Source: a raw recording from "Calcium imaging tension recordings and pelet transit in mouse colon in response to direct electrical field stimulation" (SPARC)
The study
The whole colon is removed from adult mice, flushed of its contents and perfused with oxygenated Krebs-Ringer solution at 35 degrees. The authors stimulate the colon electrically and record tension, pellet transit and calcium in the middle colon, to determine the effects on motility.

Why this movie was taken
It is one of many calcium recordings in cholinergic neurons (ChAT-GCaMP6f), nitrergic neurons (nNOS-GCaMP6f) or interstitial cells of Cajal (Kit-GCaMP6f). Here GCaMP6f (grey, brighter when calcium rises) is in cholinergic myenteric neurons. The proximal colon is stimulated at 20 Hz for 10 s while the middle colon is filmed. Single widefield view, gamma 0.8, one contrast for the whole movie. There are 479 frames, each the mean of 5 raw frames: about 0.3 s a frame and 143 s in all, if 0.060 in the file name means seconds per raw frame. Faster events are blurred by averaging. The stimulus onset is not given and the scale is uncertain. Movement and bleaching are not corrected, so tissue shifts and focus changes can alter brightness. The recording was not chosen for its content and may be uneventful.

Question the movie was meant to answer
Does calcium in cholinergic neurons of the middle colon change around stimulation of the proximal colon, and if so when and in which cells?

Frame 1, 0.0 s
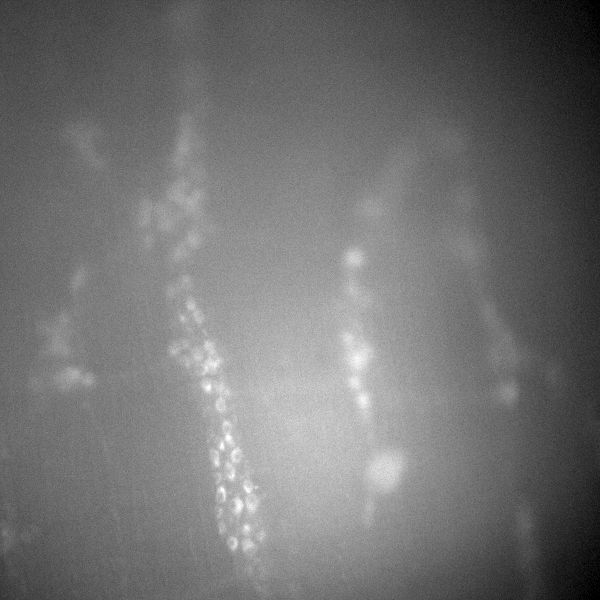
The cells in view are cholinergic neurons of the myenteric plexus, the nerve network between the circular and longitudinal muscle of the colon wall. They are packed into long, narrow ganglia, which in mouse colon usually run around the circumference. From other work, ChAT neurons include excitatory motor neurons that contract the muscle, ascending and descending interneurons, and intrinsic sensory neurons. When they fire, calcium enters through voltage-gated channels and GCaMP6f brightens. Stimulating the proximal colon should drive axons there. If descending pathways carry that activity far enough, neurons here should respond, directly or through synapses; inhibitory input or passive stretch could also alter their firing.

One ganglion is sharp enough to separate about two dozen or more cell bodies, many of them bright rings around darker centres, as expected when GCaMP fills the cytoplasm but is kept out of the nucleus. Neighbouring ganglia lie out of focus, probably because the wall curves, so their signals will mix several cells. A large, blurred round body beside the next ganglion cannot be identified.

The neurons differ in brightness, but this could reflect resting calcium, reporter expression or depth. One frame cannot show who is firing, so this is only the starting reference.

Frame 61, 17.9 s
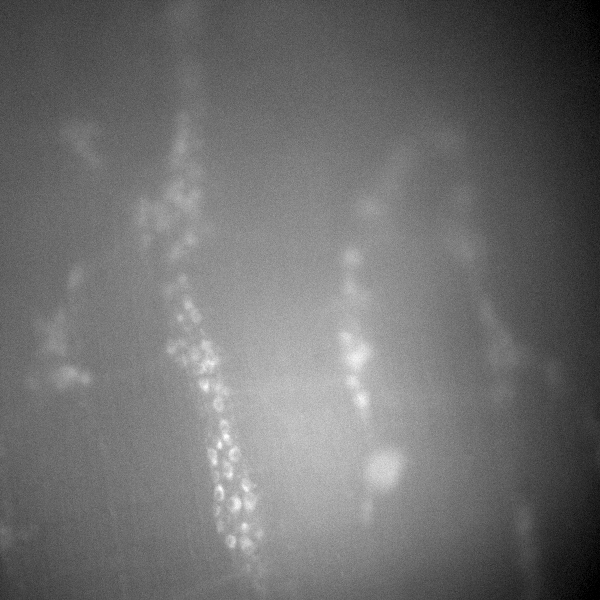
Single cholinergic neurons are firing one after another, but the ganglia do not respond together. In the sharp ganglion, one cell body brightens twice between 8.7 and 10.8 s and is near baseline by 12 s; a bent process leaving it is briefly visible too, probably as spikes invade it. Another, farther along the same ganglion, fires two separate bursts, at about 11 to 13 s and again at 14 to 15 s, with calcium nearly back to rest between them. Their neighbours hold steady, so focus or movement is an unlikely cause. GCaMP6f decays within about a second after brief firing, so rises lasting 1 to 2 s suggest short trains of spikes rather than one long discharge.

In the most distant, blurred ganglion, a spot bright at the start has faded by 3 s and a different one flares at about 6 s. The first was therefore probably an active neuron already in decline, not simply a strongly expressing one.

This scattered pattern looks like ongoing background activity, perhaps local synaptic input, and nothing ties it to stimulation. Meanwhile the wall rocks along the ganglia by about half a cell's width, peaking at about 2, 8.5 and 14.5 s. Such a rhythm of roughly nine or ten a minute is what phasic contractions driven by interstitial cells of Cajal do in this tissue [PMC11937701]. The neurons' bursts do not follow it in any obvious way.

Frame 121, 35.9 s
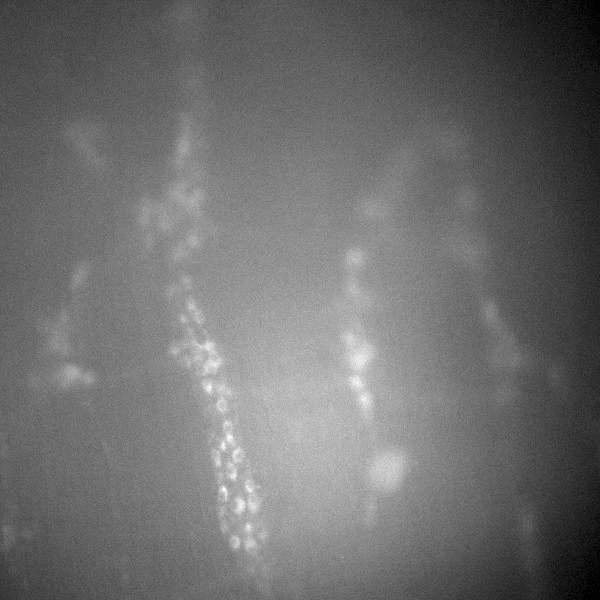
Cholinergic neurons are still firing in brief, scattered episodes, and the sharp ganglion now shows a small cluster of them. Between 18 and 20.5 s five of its cell bodies flare within about 2 s of each other, at the tract entry, in the group beside it and near both ends, while most neighbours hold steady. A spot in the neighbouring blurred ganglion follows at 20 to 22 s. At 28 to 30.5 s a neuron near the end of the sharp ganglion bursts twice; its second burst, at 29.9 s, coincides with a rise in a cell body midway along and a weaker one in the blurred spot. All are near baseline by 32.9 s.

Shared synaptic input, perhaps from interneurons within and between the ganglia, could produce such grouping. However, cells in different ganglia do not coincide more often so far than unrelated firing would, so chance remains possible. By 35.9 s spots in the flanking ganglia, including the most distant one, begin to brighten slightly, probably other active neurons.

The wall keeps rocking along the ganglia, with peaks at about 21 and 28 s, and then falls nearly still from 30 s, so the phasic rhythm has paused before any broad neuronal response. Few cells take part so far, so this still resembles ongoing activity more than a response to proximal stimulation.

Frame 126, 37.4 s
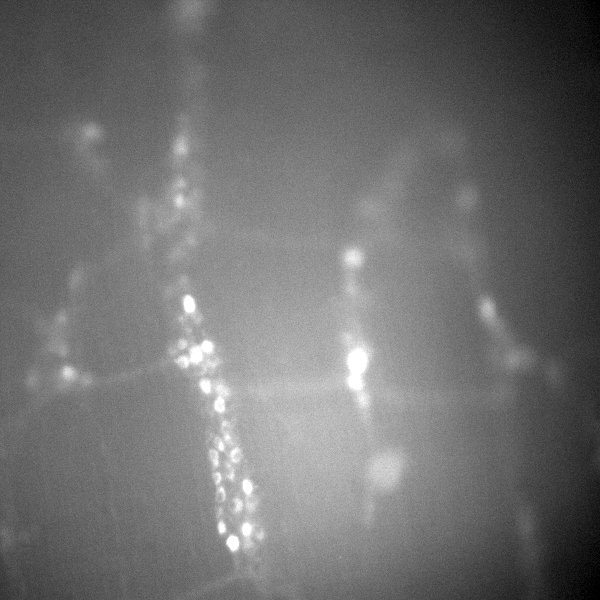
Cholinergic neurons in every ganglion with a usable view are now recruited together, a clear break from the scattered firing before. At 36.5 s calcium starts to rise, within the same 0.3 s step, in all the fibre tracts linking the ganglia, in several somata of the sharp ganglion and in the neighbouring ganglion's main cells; a spot or two in the flanking ganglia had been rising weakly since about 35.6 s. By 36.8 s several cell bodies in the sharp ganglion have flared, and more join through 37.4 s. Calcium rising in the tracts suggests that spikes are travelling along axons between ganglia, though 0.3 s steps cannot show their direction or whether axons lead somata.

The response is selective: some somata become intensely bright while many in the middle of the sharp ganglion barely change. One by the tract's entry flares at 36.8 s and has dimmed by 37.1 s. The staggered recruitment probably reflects synaptic spread, with calcium building up over repeated spikes. The unidentified round body stays steady and the wall barely moves, arguing against a focus or illumination artefact.

This is very probably the onset of proximal stimulation. In three other recordings made with the same protocol, the cholinergic response begins within about 1.5 s of this same moment, which a spontaneous motor complex would not do. In related work, proximal stimulation reached cholinergic neurons of the middle colon in about 0.9 s [PMC11937701].

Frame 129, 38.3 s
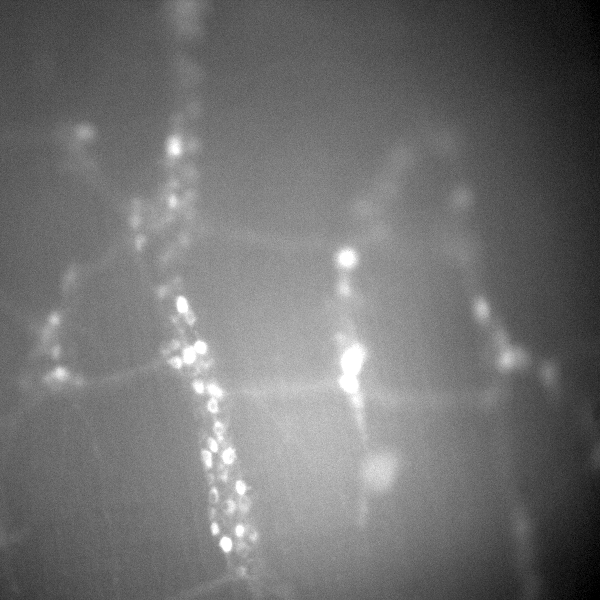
Cholinergic neurons keep their calcium raised nearly 2 s after the onset, so the recruited cells are probably still firing repeatedly rather than decaying from a single volley. The brightest somata in the sharp and neighbouring ganglia remain bright, although they are saturated on this display, so a further rise or a plateau would look the same.

Recruitment also continues. In the sharp ganglion, a soma at the tract entry brightens from 37.7 s and is intense by 38.0 s, and one in the quieter middle stretch follows by 38.3 s. Spots in the most distant ganglion also rise. These late joiners probably need more summed synaptic input, or receive it through additional interneurons.

The wall now slides by about half a cell's width, across the ganglia and thus probably along the colon. The ganglia move together with little change in spacing, so muscle outside the field may be pulling them. Some blurred spots beside the sharp ganglion look crisper, which could be focus. The round body stays similarly bright.

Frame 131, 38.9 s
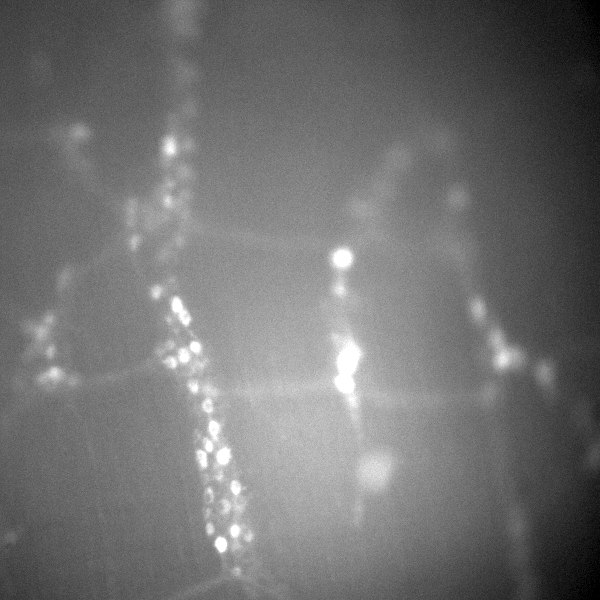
The cholinergic network stays active, but the set of neurons carrying the activity is changing. In the sharp ganglion, the soma at the tract entry that became intense at 38.0 s has already dimmed at 38.6 s and is faint by 38.9 s, and one or two cells in the cluster just along from it weaken slightly. Over the same steps, the immediate neighbour of the brightest cell at one end brightens, as do two cells in the middle stretch, and a spot in the ganglion on the far side of the blurred one rises by 38.9 s.

Opposite changes in adjacent cells rule out a common focus shift. Some neurons therefore seem to fire only a short burst, while others are recruited later or keep firing. Brief firing could reflect adaptation, such as an afterhyperpolarization, or synaptic inhibition; neither can be distinguished here.

The brightest cells remain saturated. The wall keeps sliding the same way, slightly faster by 38.9 s, with ganglion spacing preserved, so local shortening along this axis is still not evident.

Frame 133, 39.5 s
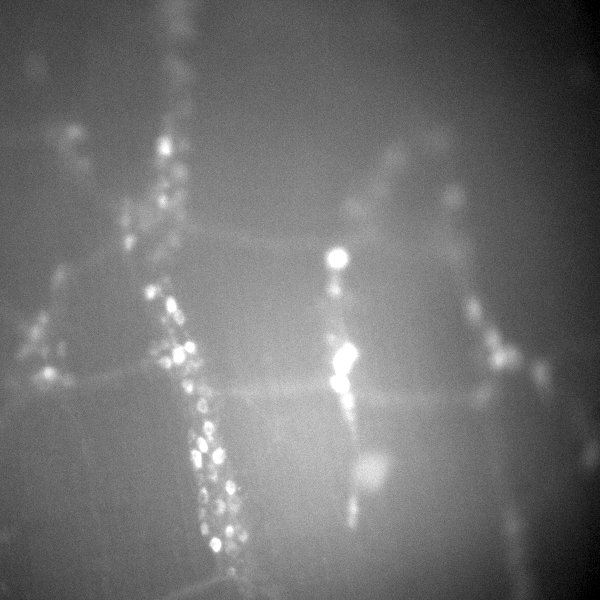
Activity keeps being redistributed among the cholinergic neurons about 3 s after onset, with new cells joining as others wane. In the middle of the sharp ganglion, two adjacent somata brighten steadily, while the intense cell across from them dims slightly. Farther along, one soma in the tract-entry cluster jumps in brightness at 39.5 s, and the lower-calcium member of the nearby bright pair fades until its dark nucleus shows again, as expected if its firing has slowed or stopped.

Recruitment also extends along the neighbouring blurred ganglion. The strand next to its brightest cells brightens progressively, and an elongated spot beyond the round body flares only at 39.5 s. These could be late-firing neurons or calcium in a fibre bundle; the blur prevents a decision.

Such turnover fits a polysynaptic network under continuing drive, but does not separate stimulation from a spontaneous motor complex. The ganglia slide together by nearly another half cell's width, with no clear local shortening.

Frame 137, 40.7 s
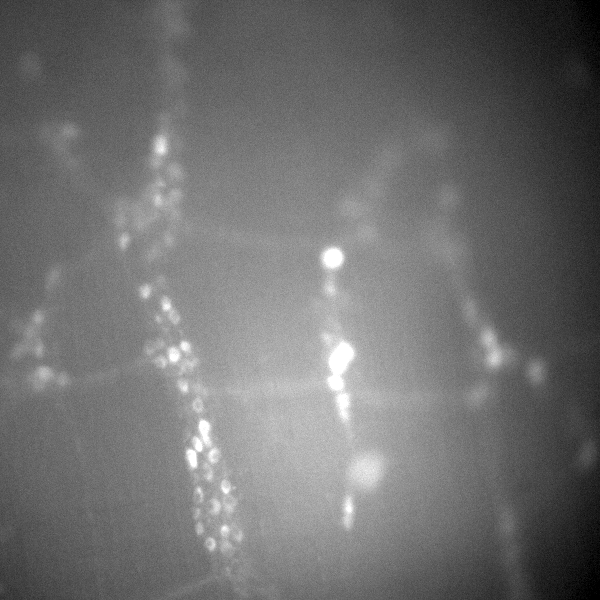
Much of the sharp ganglion is now quietening about 4 s after onset, while a few cholinergic neurons stay active or join late. Somata in the tract-entry cluster and toward both ends fade progressively, and one in the middle stretch dims until its dark nucleus shows, so these cells have probably slowed or stopped firing. Close by, a soma that was already raised climbs to saturation from 39.8 s, and the cell touching it joins abruptly at 40.7 s. That contrast, with the round body steady, argues against a focus change.

The neighbouring ganglion's brightest cells remain saturated. The elongated spot beyond the round body weakens by 40.1 s but flares again by 40.7 s, suggesting repeated bursts. Two spots in the ganglion on its far side also fade.

Adaptation, inhibition or falling synaptic drive could explain the decline. If onset marked a 10 s stimulus, firing is waning before its end. The ganglia slide together by roughly another third of a cell's width. Since the slide began, those on the leading side have moved about a third farther than those on the trailing side, so the wall here is being stretched by 1 to 2% along the colon rather than shortening. Muscle beyond the leading edge is therefore probably pulling it.

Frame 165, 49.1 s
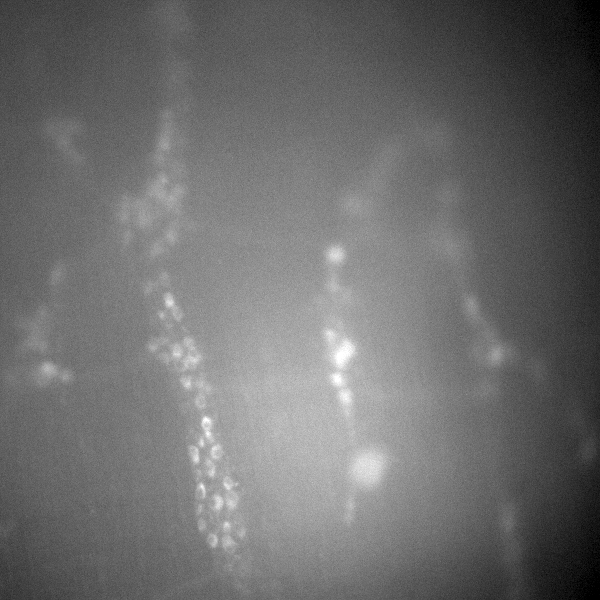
The cholinergic network winds down at different rates in different cells, and then loses its drive abruptly. In the sharp ganglion, the intense soma by the tract entry is near baseline by 42.2 s, while the brightest group farther along stays saturated until 47 to 48.8 s. One soma past this group fires late, from 44.0 to 47.6 s. The elongated spot beyond the round body does not simply fade: it bursts at 42.2, 44.3 and 45.5 s, so this neuron or fibre bundle keeps being driven every 1 to 2 s.

At 47 to 48.8 s activity briefly revives. Spots in both flanking ganglia brighten again, and by 48.5 to 48.8 s two somata in the sharp ganglion that had gone quiet flare with them. One frame later, at 49.1 s, all four visible tracts have dropped together almost to baseline, and somata across the ganglia begin to fall. Such a simultaneous end across separate ganglia fits the end of an imposed drive better than a network tiring cell by cell. The tracts were active for about 12.5 s on this clock. A 10 s stimulus would match if raw frames were taken nearer 0.05 than 0.06 s apart.

The wall reached its farthest point at about 42 s and has been held displaced since, easing back only slightly, so the outside pull lasts as long as the drive does.

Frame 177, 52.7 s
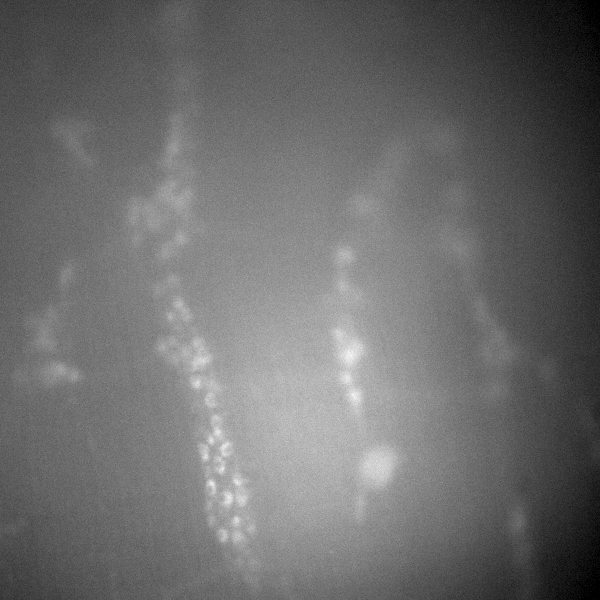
The cholinergic network is returning to quiet, with the last raised cells letting their calcium fall and no new neuron clearly recruited. In the sharp ganglion, the brightest soma fires once more at 49.7 s, dims by 50.3 s and matches its neighbours by 51.5 s. Spots in the flanking ganglia also fade at different rates. The neighbouring ganglion's main cells are no longer saturated by 50.3 s but still glow, perhaps from residual firing, slow calcium clearance or strong expression. Much of this decline precedes any movement, so it probably reflects firing stopping, although slight defocus may contribute by 52.7 s.

From about 50.9 s, nearly 2 s after the drive ended, the wall slides back across the ganglia in the opposite direction to its earlier displacement and has recovered about half of it by 52.7 s. The pull that held it has therefore been released. The sharp ganglion's cells also draw about 2% closer along its length. This could be the first weak circular muscle shortening, though tilting of the wall would look similar. Both follow the end of the evoked firing closely, so relaxation of the pulling muscle and rebound after inhibition are the likeliest explanations.

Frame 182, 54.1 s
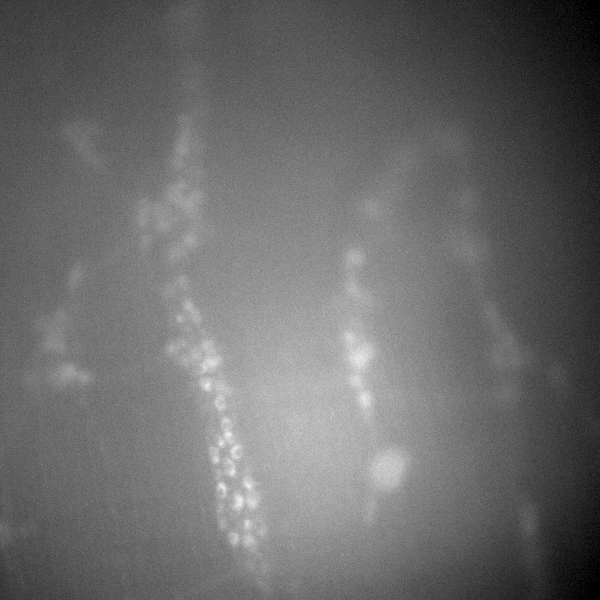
The cholinergic network stays close to rest, while the wall completes its return across the long axis of the ganglia. Over 1.4 s all the ganglia and the round body shift together by nearly a cell's width, at a fairly even pace and with their spacing preserved, and by 54.1 s they are back near where they lay before the network event. This recoil is best explained by relaxation of the muscle that had pulled the patch. The sharp ganglion's cells move slightly apart again along its length, so the 2% shortening was brief.

Most sharp somata keep their rings and dark nuclei, and none brightens clearly. The movement occurs without any renewed network-wide calcium rise, so cholinergic neurons in view are probably not its main driver.

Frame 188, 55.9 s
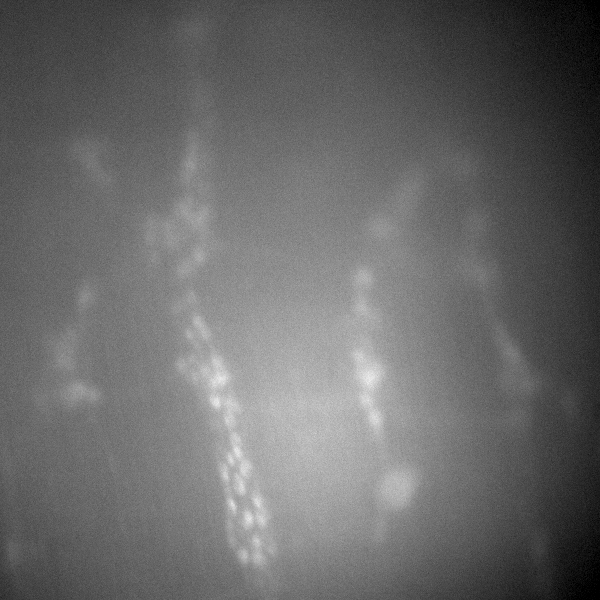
The wall has changed direction while the cholinergic network stays near rest. It drifts slowly past its resting position until about 55.0 s, then moves at increasing speed mainly along the ganglia, by well over a cell's width at 55.9 s. If the ganglia run circumferentially, this is motion around the tube, pointing to circular muscle contracting nearby or the whole colon rolling slightly. The sharp ganglion's cells draw together by only about 1%, so local circular contraction is not yet evident. The ganglion on the far side of the blurred one moves somewhat farther, so the wall may also be shearing or twisting a little. In related work, stimulating the proximal colon was often followed by a large contraction of the middle colon just after the stimulus stopped [PMC11937701], and the timing here fits that.

The somata now appear as streaks with no clear dark nuclei, but this is motion blur along the direction of travel, not calcium filling the cells. Small calcium changes are therefore hidden. No soma in the sharp or neighbouring ganglion flares and no tract re-brightens; only a strand in the far ganglion begins to brighten in the last frame. The movement is therefore probably not driven by a fresh cholinergic burst here; delayed rebound or activity elsewhere remains possible.

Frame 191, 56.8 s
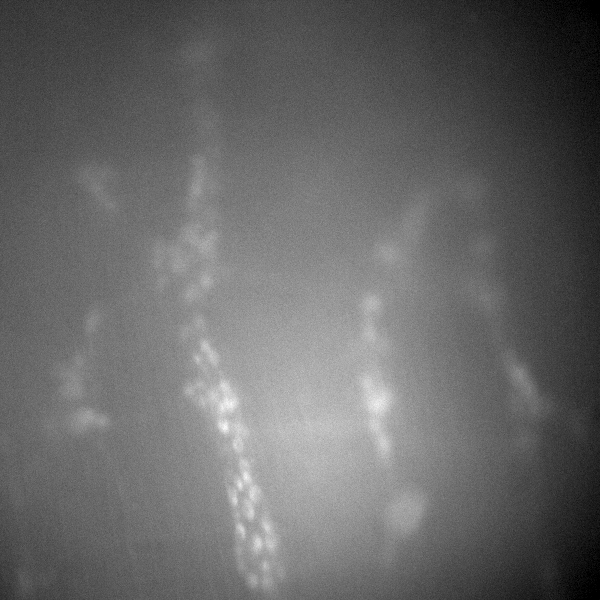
The wall keeps being carried mainly along the ganglia, but it is no longer accelerating. Over 0.9 s the cells move nearly two cell widths at a roughly even pace. All ganglia travel in the same direction by about the same distance, and the sharp ganglion's somata keep their spacing, so local circular shortening and shear gain no support in these frames. This patch is probably being pulled by muscle outside the field, or the colon is rolling slightly, though a contraction arriving here later is not excluded.

Most of the cholinergic network stays near rest: the same somata remain brightest in the sharp and neighbouring ganglia, and no connecting tract lights up. One strand in the ganglion on the far side of the neighbouring one is the exception. It rises steeply from 55.9 s and is still climbing at 56.8 s, while cells just beside it change much less. The round body dims, so focus is shifting, but a rise confined to one strand more probably reports calcium in a neuron or fibre that fires as the wall moves. Motion blur still hides small calcium changes.

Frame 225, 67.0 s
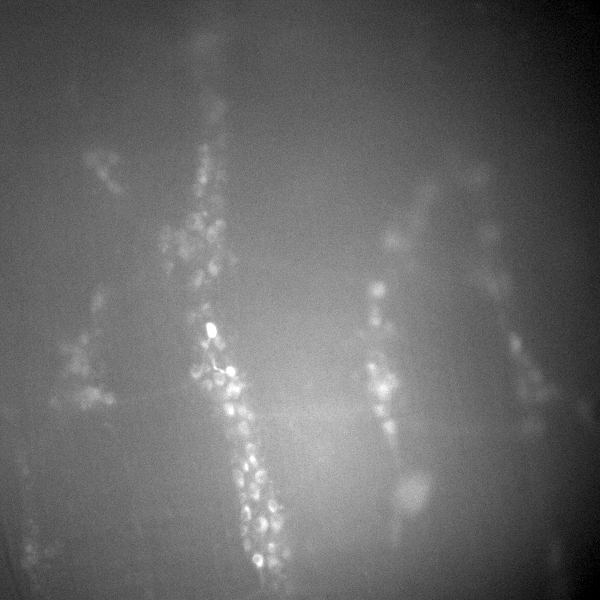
The wall itself now contracts, while individual cholinergic neurons start firing strongly again. The push along the ganglia peaks at about 57.7 s, some four cell widths from rest, and the tissue then recoils by more than half of this by 61 s. As it recoils, the sharp ganglion's cells draw together along its length by about 6% at 59 s, spread again by 63 s, and draw together by about 5% at 65.5 s during a second, smaller push. Spacing across the ganglia does not shrink, so this fits local circular shortening better than a change of depth, although tilt could contribute. The contraction follows the end of the evoked network firing by about 10 s. Its two pulses are about 6.5 s apart, the interval of the earlier rocking, so phasic contraction has probably resumed more strongly.

Firing resumes in small groups. At 59.8 to 60.4 s four somata spread along the sharp ganglion flare, two of them saturating at 61 s; one of these and a neighbour flare again at 62.5 s. At 67.0 s three somata in this ganglion and a spot in the most distant one brighten in the same 0.3 s step. A fine neurite bends from one of these cells toward another; its calcium probably reflects spikes invading the process, but contact cannot be established. Such timing points to shared input. Better focus makes rings and dark nuclei clear again but cannot explain flares this selective.

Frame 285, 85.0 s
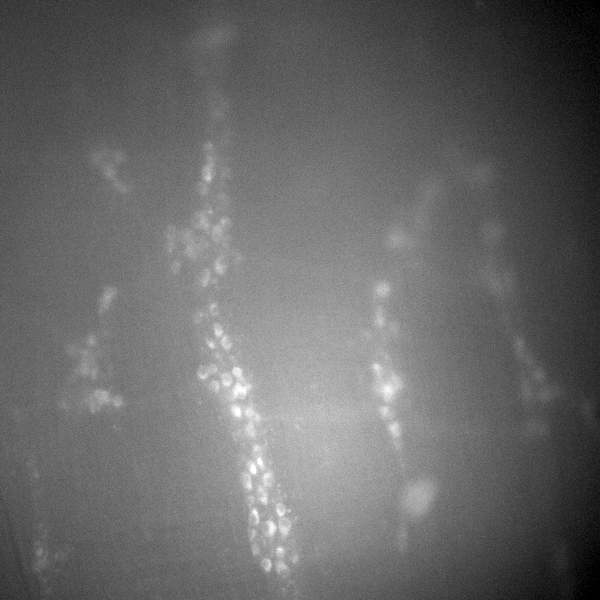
The cholinergic network has settled back into sparse, cell-by-cell firing, and the flares at 67.0 s did not grow into a second network event. Both intense somata and the third near the ganglion's end are close to baseline by 70.0 s. The neurite is lost with them while neighbouring rings stay sharp, so it was probably visible because its own calcium was raised.

A different soma, beside the bright group in the sharp ganglion, is active from 70.9 to 73.9 s. In the most distant ganglion, a spot also raised at 67.0 s bursts again at about 77 and 79 s, so this neuron bursts repeatedly. From 80 s two or three further somata in the sharp ganglion fire in turn.

This resembles the activity before 36 s, so the coordinated response left no obvious lasting excitation or silence. The wall now rocks along the ganglia by about half a cell's width every 6.5 s, peaking at about 71, 78 and 85 s, and the sharp ganglion's cells draw together by 1 to 2% about a second after each peak. Phasic circular contractions have therefore resumed, smaller than the pulses just before. They keep their rhythm without a network burst, as expected of myogenic contractions driven by interstitial cells of Cajal [PMC11937701].

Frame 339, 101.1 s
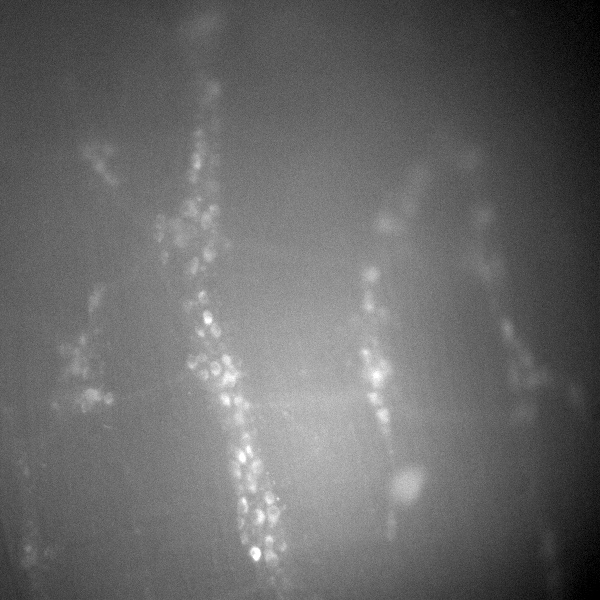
Cholinergic neurons remain in sparse firing, but now some of them fire together across ganglia. After a quiet spell, with one flare at 87 to 89 s in the blurred stretch of the sharp ganglion, two somata of this ganglion start within 0.6 s of each other: one at the far end of the bright group from 95.1 s, and one at the tract entry from about 95.5 s, with a short point toward the tract that may be the start of a process. The tract-entry cell is near baseline by 98.7 s, while the other bursts on past 101 s.

At 100.5 s, within one 0.3 s step, the bursting cell brightens again together with a soma near the ganglion's opposite end and, more weakly, cells in the neighbouring ganglion and in the ganglia to either side. Cells in separate ganglia rising in one step, with others between them silent, do not look like a wave spreading from neighbour to neighbour. Common input through selective long connections fits better than independent bursting. Compared with 37 s few axons can be active, since no tract clearly brightens.

The ganglia drift together by about a cell's width across their long axis. The rocking is weaker, with shortening of no more than 2%, and nothing in it marks the joint burst, so these few cells bring no visible extra contraction.

